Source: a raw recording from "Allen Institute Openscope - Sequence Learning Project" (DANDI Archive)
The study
Head-fixed mice passively watch three 2 s natural movie clips (A, B, C) while two-photon microscopy images four visual cortical areas at two depths each, before, during and after training on the fixed order A-B-C. It asks whether cortical neurons come to predict a learned sequence, and whether this is common to several areas.

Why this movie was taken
It samples a training session (two earlier ones on record), repeats 127-137 of 500, 13 min in. Awake female mouse, 148 days old, Cux2-CreERT2;Camk2a-tTA;Ai93; anteromedial visual cortex (AM), 181 µm deep. GCaMP6f in upper-layer excitatory neurons brightens when a cell fires. Left: fluorescence, fixed contrast. Right: same field as dF/F against each pixel's median in this clip, 0% black to +28% white; flickering speckle is noise. Clips run back to back: A starts at 0.8 s, B at 2.8 s, C at 4.8 s, repeating every 6 s (C is on at 0 s). Running speed reads 0 throughout. 142 frames over 59.32 s, about 0.42 s apart, each averaging 4 raw frames; motion-corrected, cropped, shrunk and smoothed. Pixels 1.21 µm. Brief events are blurred, and steady brightness is removed on the right.

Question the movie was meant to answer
Which cells, if any, change brightness during the repeated sequence, when, and is there any consistent relation to clip A, B or C?

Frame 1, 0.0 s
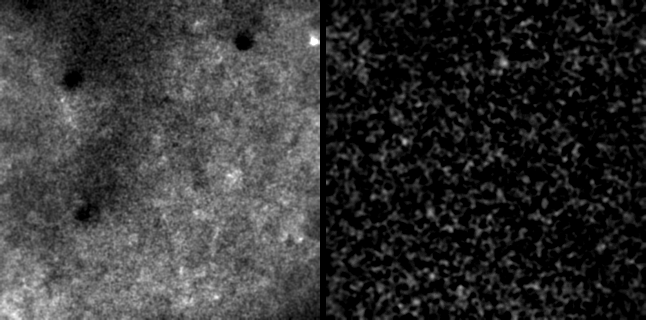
Upper-layer excitatory neurons of the anteromedial visual area, AM, fill this plane of cortex 181 µm down, their somata embedded in a felt of dendrites and axons that also carries GCaMP6f. When a neuron fires, calcium enters through voltage-gated channels, binds the sensor and brightens the cell; clearance and unbinding take several hundred milliseconds, so a short burst outlasts its spikes. AM receives input from primary visual cortex and other higher areas, and local inhibition generally keeps layer 2/3 firing sparse. The experiment asks whether repeating A-B-C lets these cells anticipate the next clip, or whether they simply respond to what is on screen.

At this moment clip C is playing to a stationary mouse and the population is mostly quiet. Diffuse neuropil fluorescence dominates, with few distinct somata, as expected if resting cells hold little calcium. Three round unlabelled gaps are probably vessels crossing the plane, and the broad dim band is probably the shadow of a vessel nearer the pia. Relative to each pixel's median, only one small spot, between the upper-right vessel and the centre of the field, stands slightly above the speckle; it could be a weakly active cell or process, but one frame cannot separate that from noise.

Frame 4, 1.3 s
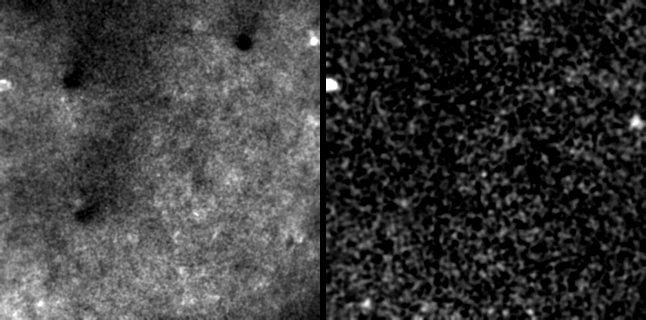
A few neurons fire around the change from clip C to clip A, while most of the population stays quiet. The clearest is a cell at the left edge, beyond the upper-left vessel: it is faint at 0.8 s, then by 1.3 s shines as a small ring, probably a soma whose cytoplasm holds GCaMP6f and whose nucleus excludes it. A second cell near the opposite edge brightens only at 1.3 s, about half a second into A, which is late enough for a visual response to the new clip. The left cell's faint start falls in a frame that may straddle the switch, so late C, anticipation of A and a fast response to A all remain possible.

A lower-right cell rises at 0.8 s and has largely faded by 1.3 s, consistent with a brief burst. The background also lifts by about 2.5% over the whole field at 1.3 s, perhaps as a shared neuropil response. The earlier spot did not persist. One transition cannot establish clip preference; later A onsets will test it.

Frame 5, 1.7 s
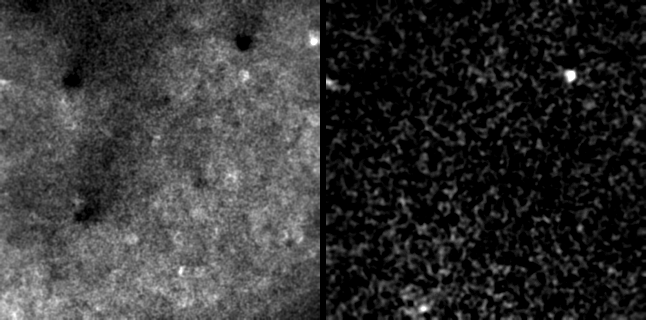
Activity passes to a different neuron as clip A continues, while the cells that fired near its start fall silent. Just below the upper-right vessel, a compact cell that was at most faint at 1.3 s now stands out strongly, about 30% above baseline 0.9 s into A. It probably fired a burst within the last half second, too late for the switch from C alone to be the likely trigger; a feature partway through A, or spontaneous firing, fits better.

The left-edge cell has dropped to a faint remnant and the opposite-edge cell has returned to near baseline, as expected once spiking stops and calcium is cleared. A weaker spot near the lower edge may be another active cell, but needs to recur. The lift over the field has also largely subsided, so any neuropil response was brief. Different cells at different moments of A could reflect sparse coding of its content, though one pass cannot show that.

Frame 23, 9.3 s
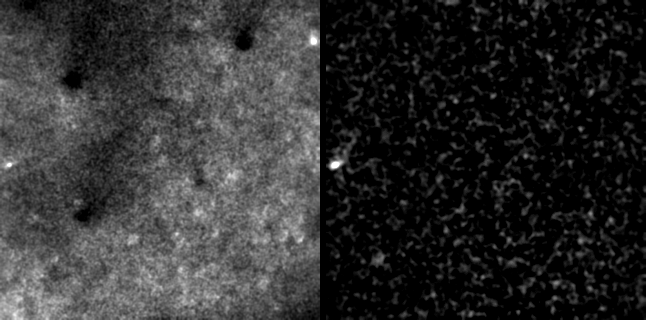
Sparse firing continues through the rest of the first cycle and into the next, and one neuron already repeats its place in the sequence. The cell just below the upper-right vessel fires again 0.8 s into the second A, at 7.6 s, close to its 0.9 s timing in the first, and has largely faded by 8.0 s. Two passes at the same moment favour a feature of A over spontaneous firing.

Separated neurons also rise together as B gives way to C. At 5.0 s, 0.2 s into C, a cell near the centre, already faint at the end of B, another farther below the upper-right vessel and a compact cell right of centre are all active; the last peaks 0.7 s into C. Shared input at the switch could recruit them, but the faint start leaves late B, anticipation and a fast C response open.

Other firing is scattered. A lower-left cell and the cell left of the upper-right vessel rise about 0.6 s into B. That second cell brightens again from the end of C into A, followed by a lower-left soma 0.4 s into A, a cell just beyond the lower-left vessel 1.2 s in, and a small elongated left-edge source at the start of B, a soma cut by the plane or a process.

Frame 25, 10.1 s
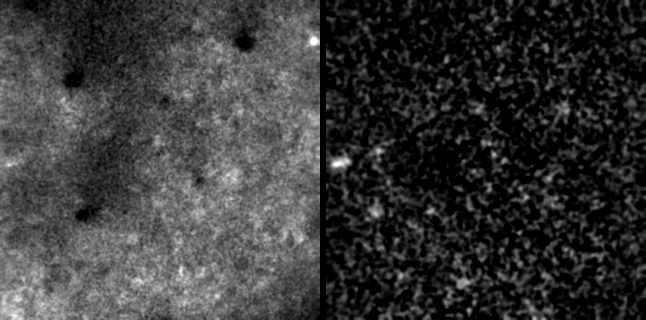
The left-edge source stays raised through 1.3 s of clip B, so it is either still firing or slowly clearing calcium from a strong burst. It weakens by 9.7 s, then looks elongated at 10.1 s without becoming more intense, so a second burst is not required. This outlasts the single-frame events elsewhere, but one pass of B cannot show a preference for that clip.

At 10.1 s dF/F also lifts by about 2% over the whole field, with faint patches left and right of the lower-left vessel and near the lower edge. The tissue structure between cells keeps its pattern, so a movement in depth is not needed to explain this; shared input raising calcium in dendrites and axons is the simpler reading, though a brief change in excitation or collection would look the same. None of the faint patches is yet secure as a firing cell, and no clearly new neuron stands out.

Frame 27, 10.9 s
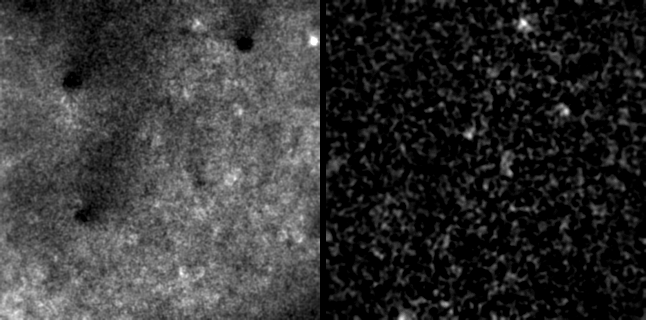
A set of neurons fires as clip B gives way to C, and three of them also rose at the first such switch. By 10.9 s the near-centre cell, the cell farther below the upper-right vessel and, more strongly than before, the cell left of that vessel have brightened together, with a source at the bottom edge. Recurrence at the same switch points to shared input tied to the sequence rather than to independent spontaneous bursts. This frame may straddle the onset of C, and the cell below the vessel was already faint at 10.1 s, so late B, anticipation and a fast response to C cannot be separated.

Just before, at 10.5 s, a compact cell right of the lower-left vessel peaks from a faint start at 10.1 s and is gone by 10.9 s. The patch near the lower edge sharpens into a small soma-like spot before fading, so it was probably a real cell after all.

The left-edge source falls to about half by 10.5 s and leaves a faint remnant at 10.9 s, as expected when spiking stops and calcium is cleared.

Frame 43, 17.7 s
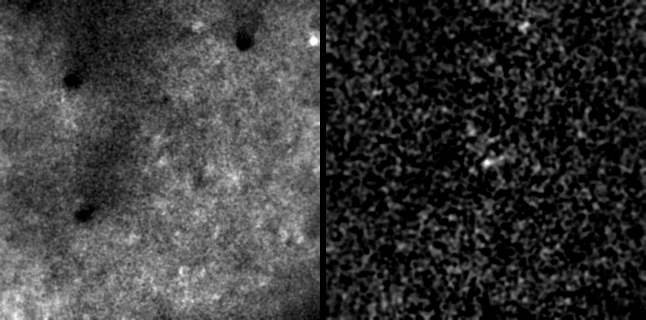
The same neurons fire together for a third time, and most strongly, as B gives way to C. At 16.8 s the near-centre cell and the cell farther below the upper-right vessel each brighten by more than 30%, with the cell left of that vessel. The last peaks at 17.2 s, 0.4 s into C, when the cell below it joins. Three successive switches make shared, sequence-linked input likely, though this movie's fixed order cannot separate the end of B from the start of C. At 17.7 s all are fading while an elongated source, perhaps a soma with a process, brightens near the centre.

The cell just below the upper-right vessel also keeps its place in the third A. It fires strongly at 13.5 and 13.9 s, 0.7-1.1 s into the clip, and has faded to a weak spot by 1.5 s, so it has now responded in all three passes.

Firing otherwise stays scattered. A left-edge cell fires 1.0 s into the second C, a lower-right cell bursts strongly at the end of A, and a ring-shaped soma right of centre follows 0.8 s into B. The first A-onset cells stay silent, so their responses were not reliable.

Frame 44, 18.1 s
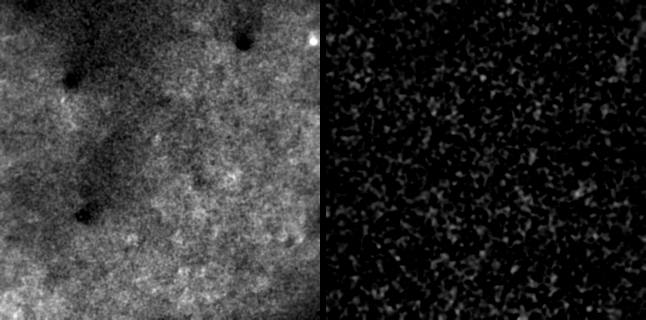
The neurons active earlier in clip C have fallen silent, and no clearly new one replaces them. The cell left of the upper-right vessel and the near-centre cell peaked by 17.2 s, were already weaker at 17.7 s and reach the speckle at 18.1 s, 1.3 s into C. This decline over about 0.9 s fits spiking that stopped early in C and calcium being cleared. The elongated source near the centre lasts for only one clear frame, which GCaMP6f allows after a short burst.

The background falls with them. It stood about 2% above its median at 17.2 and 17.7 s and is now back at baseline over the whole field, while the pattern of tissue structure is unchanged. Reduced activity in the surrounding dendrites and axons would lower the signal this way, as part of the same early-C response, although a brief optical change cannot be excluded. No tissue movement is needed to explain the loss. The faint patch at mid-right is not secure as firing.

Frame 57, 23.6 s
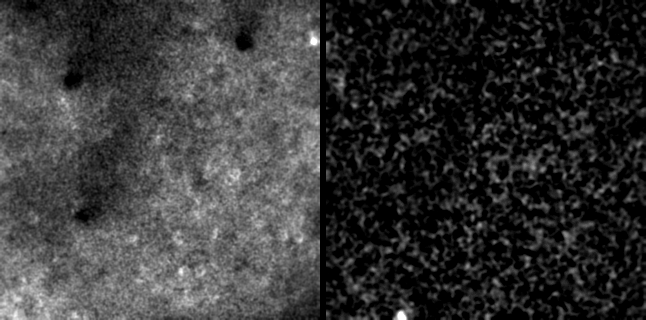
One neuron now has good evidence for a link to a clip. The cell just below the upper-right vessel rises 0.6 s into the fourth A and fires strongly at 1.0 s, so it has responded in all four passes, always between about 0.6 and 1.1 s into the clip, and not in B or C. A feature partway through A probably drives it. In primary visual cortex, responses to repeated natural movies likewise come as sparse episodes fixed in time but variable in strength (PMC8397750).

Activity then passes to others. Several cells fire together at the end of A. The cell left of that vessel fires from 0.2 to 0.7 s into B, as it did weakly early in the first B, which argues against a C preference; it may respond to clip changes. The bottom-edge cell rises 1.5 s into B, before the switch, and stays bright 0.8 s into C. A compact cell below the upper-left vessel and another at the lower edge join it near 22.7 s, but the three-cell group of earlier switches returns only weakly. Late-B content or anticipation could both drive the early riser.

The background lifts by about 1.5% by 23.6 s, probably through neuropil activity.

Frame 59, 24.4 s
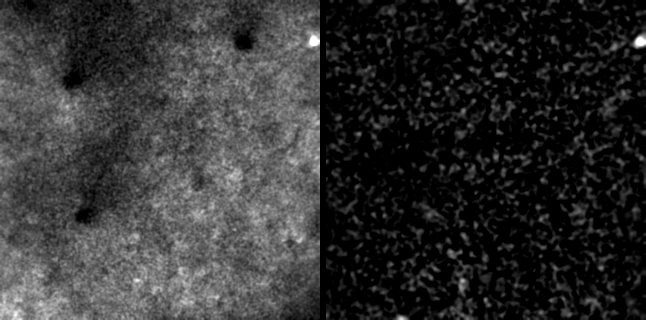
One neuron hands over to another as clip C runs toward its end. The cell at the lower edge, bright 0.8 s into C, drops sharply by 24.0 s and leaves a faint remnant at 24.4 s. This fading over several hundred milliseconds fits spiking that has stopped and calcium being cleared.

A compact cell at the right edge, beyond the upper-right vessel, then rises from a trace at 24.0 s to a strong signal 1.6 s into C. It is bright even at rest, so it probably holds much GCaMP6f, is filled with it, or has high resting calcium. Its rise probably reflects a late-C burst, either to a feature of the clip or spontaneous. Such a bright object would also gain dF/F from a slight shift in tissue position, but the surrounding tissue keeps its pattern here, which makes that less likely. The background lift at 23.6 s has subsided, and the rest of the population stays near baseline.

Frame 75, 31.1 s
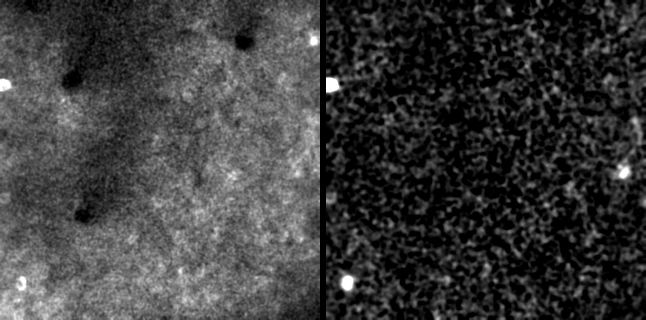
Strong firing returns near the start of clip A. By 31.1 s, 0.3 s into A, three separated neurons are bright that were silent at 30.7 s, so their calcium rose within about 0.4 s of the switch. The left-edge ring beyond the upper-left vessel is the first A-onset cell. The cell near the right edge, trailing a thin curved process that is probably a dendrite, lies about 60 µm from that cell's earlier partner, which itself rises only faintly, so it is a different neuron. The third, in the lower-left corner, is a ring-shaped soma. A fast A response fits best, though late C or anticipation is not excluded. As other A onsets lacked this response, any locking is intermittent.

The cycle before was not quiet. The cell just below the upper-right vessel rises weakly 0.9 s into A, its fifth pass at that moment. At 27.3 s, 0.5 s into B, the cell left of that vessel fires strongly together with a lower-left cell, and the same pair had risen 0.6 s into the first B. Having fired early in both B and C, the cell left of the vessel is not selective for C. The near-centre cell rises weakly at the end of B, and another near-centre source 1.1 s into C. The late-C right-edge cell does not repeat.

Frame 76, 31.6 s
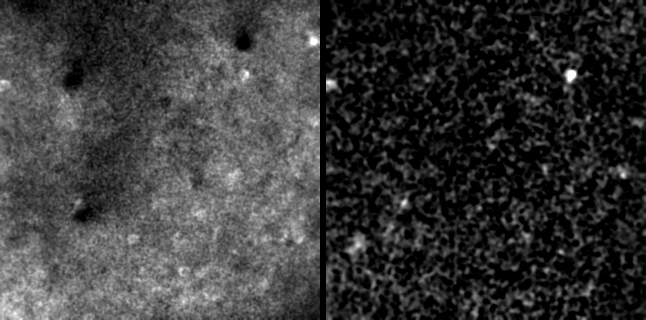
The neuron just below the upper-right vessel fires again 0.8 s into clip A, strengthening its claim to be driven by a feature partway through that clip. It goes from background to a strong compact soma within one frame, and has now risen in each of the six A presentations, by between 11 and 30% and always within the same half second or so. This fits a response whose timing is fixed and whose strength varies. Firing after A has begun does not require prediction.

The left-edge and right-side cells fade to small remnants, as expected if spiking has stopped and calcium is clearing. The left-edge ring and the newly active cell repeat their order in the first A, but the ring was silent in the passes between, so its part in that order is occasional.

The lower-left corner cell falls to near baseline within one frame. Short GCaMP6f transients can do this over 0.4 s, and the tissue pattern is unchanged, so a depth shift is not needed. The weak patches above that corner and beside the lower-left vessel are not secure as firing cells.

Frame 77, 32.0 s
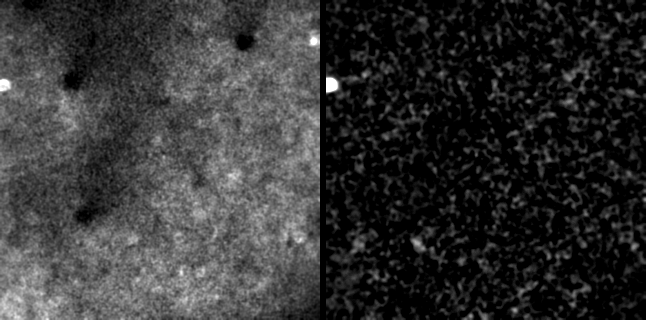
The ring-shaped neuron at the left edge becomes strongly active again 1.2 s into clip A, probably through a second burst only about a second after the first. Its signal falls to a third and climbs back to the brightest in the field within two frames, so my reading that its spiking had stopped held only briefly. In the first A it was already fading by 0.9 s, so the cell looks less like a pure onset responder and more like one that fires variably during A.

The neuron below the upper-right vessel drops from 30% to a faint remnant of about 8% in 0.4 s, an ordinary decline for GCaMP6f after a short burst. Its response therefore occupies only a brief part of the clip. The tissue pattern is the same as before, so the left-edge cell's dip and return are probably two real bursts rather than movement through the plane. A weak patch below the lower-left vessel is not secure as firing, and the other weak patches fade.

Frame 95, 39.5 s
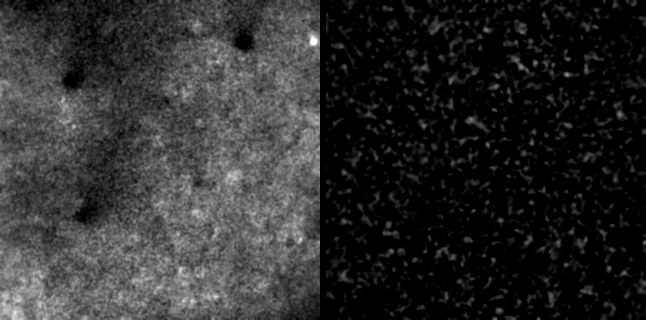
The left-edge ring-shaped neuron is now the second candidate for a link to clip A. It is silent 0.2 s into the seventh A, rises at 1.1 s and is strongly active 1.5 s in, and by 39.5 s, 0.7 s into B, it is quiet again. Its three active passes (first, sixth, seventh) all fall in A but at scattered times, so general drive or arousal during A, or chance, fits better than one timed feature. The cell below the upper-right vessel shows at most a trace in this A, its weakest pass so far.

Before this, a right-edge cell low in the field bursts 1.6 s into the sixth A, and a ring-shaped soma below and right of the lower-left vessel fires 0.4 s into B. At 34.5 s, 1.7 s into B, two lower-edge neurons fire strongly, with a weaker pair between the left vessels. They lie at different places from the late-B group at 22.7 s, so that group did not return; the lower-left one is the corner soma that fired at the start of A, and the other had fired late in an earlier A, so neither is tied to late B. As C begins, the near-centre cell and the one farther below the upper-right vessel rise only weakly. A lower-left cell fires from late C into A, and the cell left of that vessel 0.3 s into B.

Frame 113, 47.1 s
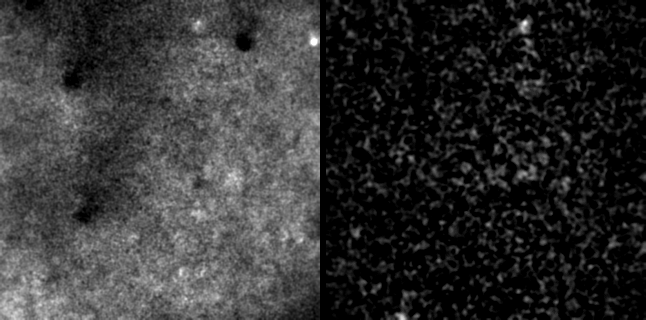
Neurons fire again around the switch from B to C, while isolated cells fire elsewhere in the cycle. At 40.8 s, as C begins, the near-centre cell brightens by about 20%, together with a lower-left source and the bottom-edge cell. This is the same near-centre cell that fired at the first three switches to C, and it has not stood out within A, so it is now the best candidate for a link to that transition. Its usual partner farther below the upper-right vessel is silent this time.

At 47.1 s, 0.3 s into the next C, the bottom-edge source is raised again, after a rise 1.1 s into B, and the cell left of the upper-right vessel fires, with only a faint trace at the near-centre cell. Late B drive, anticipation and a fast C response remain unresolved.

Between these, a compact cell right of the lower-left vessel fires from 1.8 s into A to 0.2 s into B, when a cell at the upper edge joins it, then a right-edge cell 1.1 s into B. From 44.6 s weak signal also spreads over parts of the right half, perhaps neuropil activity. Both A candidates are silent: the left-edge ring and, for the first time, the cell just below the upper-right vessel, so neither is reliable on every repeat.

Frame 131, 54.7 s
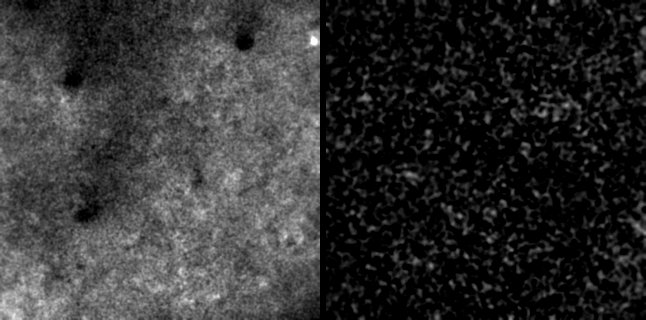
The neuron left of the upper-right vessel fires again early in C, but its record does not support a preference for that clip. It is silent late in B, bright at 53.0 s, 0.2 s into C, and fading at 53.4 s, in the same place as at 47.1 s. Earlier it also fired early in B at 21.0, 27.3 and 39.1 s and around the C-to-A change at 6.7-7.2 s. A neuron driven by clip changes, or by features early in both B and C, fits better. The near-centre and bottom-edge cells do not stand out with it at this switch.

Elsewhere, sparse firing passes between cells. Around 1.2 s into C a near-centre source, distinct from the onset cell, fires as it did at similar times in two earlier Cs, followed by a spot below and left of the upper-right vessel and a lower-edge source. Two neighbouring sources right of centre fire as A starts, and one fires again 0.8 s in and clears by 50.9 s. The cell just below the upper-right vessel is silent throughout this A, its second miss in a row. At 54.7 s, as A approaches, no distinct soma anticipates it.

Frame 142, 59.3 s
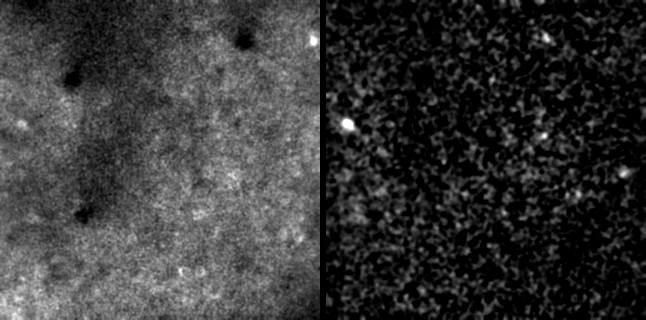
The neuron just below the upper-right vessel resumes its place in the sequence after missing two presentations of A. It brightens 0.7 s into the tenth A and has cleared by 56.4 s, matching its earlier timing. With seven clear responses in ten passes, one trace and two misses, drive by a feature partway through A is well supported, as a response that is fixed in time but variable in strength.

Other firing is scattered. A lower-left soma fires 0.3 s into A and a ring-shaped soma toward the lower edge bursts 1.6 s in, followed in B by a right-edge source, a bottom-edge source that outlasts one frame, and a soma right of centre. The left-edge ring gives a weak rise as A ends.

No cell stands out 1.7 s into B, so late-B activity is not a reliable anticipation of C. By 59.3 s, 0.5 s into C, a compact cell on the left side is brightest; it lies well below and inward of the ring and is a different neuron. A modest source near the upper-right vessel is about 30 µm from the cell left of that vessel, which stays at baseline, so neither that cell nor the near-centre onset cell repeats strongly. The right-edge source recurs, and the background lifts by about 2%, perhaps through neuropil activity. Overall, the movie supports variable clip-related responses, not demonstrated prediction.

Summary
Upper-layer excitatory neurons in AM receive visual and other cortical input, while local inhibition generally keeps their firing sparse. Spikes admit calcium, which brightens GCaMP6f until it is cleared. In this movie most cells stayed near baseline, and a few at a time fired briefly, often different cells in successive cycles.

Just below the upper-right vessel, one neuron fired partway through A, near 1.7, 7.6, 13.5, 19.8, 25.7, 31.6 and 55.5 s, and never clearly in B or C. Near the centre, another rose as B gave way to C at 5.0, 10.9, 16.8 and 40.8 s, and weakly near 28.6 and 34.9 s. A partner farther below the vessel joined it at 5.0, 10.9, 16.8 and weakly 34.9 s. Left of the upper-right vessel, a cell fired early in C (10.9, 17.2, 47.1, 53.0 s) but also early in B (3.4, 21.0, 27.3, 39.1 s) and near 7.2 s. A left-edge ring-shaped soma fired in A at 1.3, 31.1-32.0 and 38.3 s, at scattered times.

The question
The movie answers this largely. One neuron has a consistent relation to A: seven clear responses and one trace in ten passes, 0.6-1.1 s into the clip, more regular than in any of 1,000 shuffles of its activity within cycles. In a training session three days earlier (rec_16015382, same mouse), the cell at the matching place responded in all ten As at the same moment, so the link is unlikely to be chance. The near-centre cell is the best candidate for the B-to-C change, and the matching place in that earlier session also brightened as C began. The cell left of the vessel is not selective for C. No cell was reliably tied to B alone. Prediction is not shown: the A response comes after A has begun, and rises near switches could reflect the outgoing clip, anticipation or a fast response, because the order never changed.

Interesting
1. A response fixed in time but variable in strength. The A cell ranged from 30% to nothing while the mouse stood still. Primary visual cortex shows similar timed episodes of varying gain (PMC8397750). Fairly sure of the locking, not of the cause of the variation; test with pupil and body video across all 500 repeats.

2. Early C recruits more than single cells. Away from active cells the background averages slightly higher, by under 1%, in the first second of C than at other times, and a similar rise appears in the earlier session. Shared visual drive at C onset is the simplest reading, learned expectation another; test with omitted or swapped C. Tissue structure shows no detectable depth shift in any frame, though shifts of a few micrometres could escape.

3. A persistently bright right-edge cell. It shines at rest in every frame and in both earlier recordings of this field, so the cause is lasting: excess sensor, high resting calcium or poor health. Test with a depth stack and a lifetime-based calcium measurement.

